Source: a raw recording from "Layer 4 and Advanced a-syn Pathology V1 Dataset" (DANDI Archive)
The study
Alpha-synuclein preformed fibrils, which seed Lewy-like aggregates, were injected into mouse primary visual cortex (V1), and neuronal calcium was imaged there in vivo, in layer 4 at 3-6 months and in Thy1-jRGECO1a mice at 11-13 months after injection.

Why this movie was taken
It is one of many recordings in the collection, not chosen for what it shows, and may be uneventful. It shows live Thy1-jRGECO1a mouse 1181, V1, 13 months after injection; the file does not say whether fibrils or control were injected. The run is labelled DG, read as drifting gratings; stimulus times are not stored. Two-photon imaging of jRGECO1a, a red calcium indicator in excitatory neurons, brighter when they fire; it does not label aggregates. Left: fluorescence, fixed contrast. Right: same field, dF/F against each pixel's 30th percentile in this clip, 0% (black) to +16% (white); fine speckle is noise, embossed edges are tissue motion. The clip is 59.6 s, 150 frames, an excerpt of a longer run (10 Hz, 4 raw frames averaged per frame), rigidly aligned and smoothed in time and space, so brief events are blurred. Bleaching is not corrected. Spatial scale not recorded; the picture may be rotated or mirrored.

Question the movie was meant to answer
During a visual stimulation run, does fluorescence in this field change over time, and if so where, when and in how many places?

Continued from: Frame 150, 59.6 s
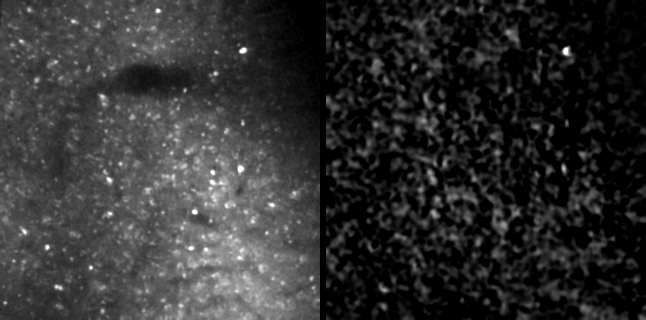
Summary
In mouse V1, firing lets calcium into excitatory neurons, where jRGECO1a binds it and brightens; pumps then clear the calcium and the signal fades. Here the indicator shows neuropil, a mesh of dendrites and axons, around many ring-shaped profiles that are probably cell bodies with dark nuclei, beside a probable blood vessel. The field brightened weakly and diffusely many times, for example at 1.2, 3.2, 9.2, 14.8, 27.6, 33.2 and 37.2 s, by a few percent for about one to three seconds; the vessel lumen brightened with most of these. The largest rise, at 37.2 s, was strongest toward the lower side edge, and that region rose again near 43.6, 45.6, 47.2, 49.2 and 53.2 s. From 56.4 to 58.4 s a rise spread from central tissue outward. The cortex also moved repeatedly, putting shifting bright and dark edges on puncta that stayed bright in raw fluorescence, and smearing them near 1.6 and 56.8 s. In quieter phases, such as 6.4 and 19.2 s, little changed. No cell body clearly responded.

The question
Partly answered. Fluorescence does change over time, but its neuronal origin is unproven. Broad rises recur throughout the clip over a slow decline of about 2%, and one region, toward the lower side edge, rises separately most often (43.6, 45.6, 47.2, 49.2 and 53.2 s). Two findings favour a change in light or focus: the vessel lumen, which holds no labelled neurons, follows most of the broad rises, and fine structure in the lower side region, including stable puncta, usually brightens in proportion to its background. Out-of-plane neuropil could still add to both. Nearly all compact changes are displacement: once small local shifts are allowed for, none in well-lit tissue exceeds about 15%, whereas another mouse's recording shows compact rises of 35-55%. Two puncta remain unexplained by sideways shift, one left of the vessel, bright until about 12 s, and one at the vessel's narrow end, brighter near 3.2 and 36.8 s; depth movement is likelier than calcium. The count of proven active places is therefore zero, not proof of silence. Without stimulus times, nothing can be assigned to gratings; without treatment, nothing to fibrils.

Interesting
1. The tissue toward the lower side edge brightens by 3-4% roughly every 2 s from 43.6 to 49.2 s, and again at 53.2 s. Its dendrites and axons might share recurring input, but puncta there mostly brighten in the same proportion, so changing blood absorption, optics or focus is likelier. Confidence is moderate. Recording a calcium-independent reference fluorophore, locomotion and stimulus times together would test this.

2. Many puncta stay bright in raw fluorescence from 0.0 to 59.6 s while the background fluctuates. They may be indicator held in lysosomes, known in mouse V1 for jRGECO1a and poorly responsive to calcium (PMC4846379, PMC6181368), or lipofuscin in old tissue. I am fairly confident that steady brightness is not firing, but unsure of their identity. Emission spectra, unlabelled age-matched mice and LAMP1 staining could separate these.

3. The cortex alternates between movement and relative stillness, as at 13.2 and 19.2 s. Bouts of body movement or arousal could cause this and also change V1 activity and blood flow. In awake mouse V1, shifts in depth of several microns can mimic activity in small structures (PMC7318612). Movement is well supported, its cause only a guess. Synchronised body video, pupil tracking, respiration and vessel-diameter measurements would help.

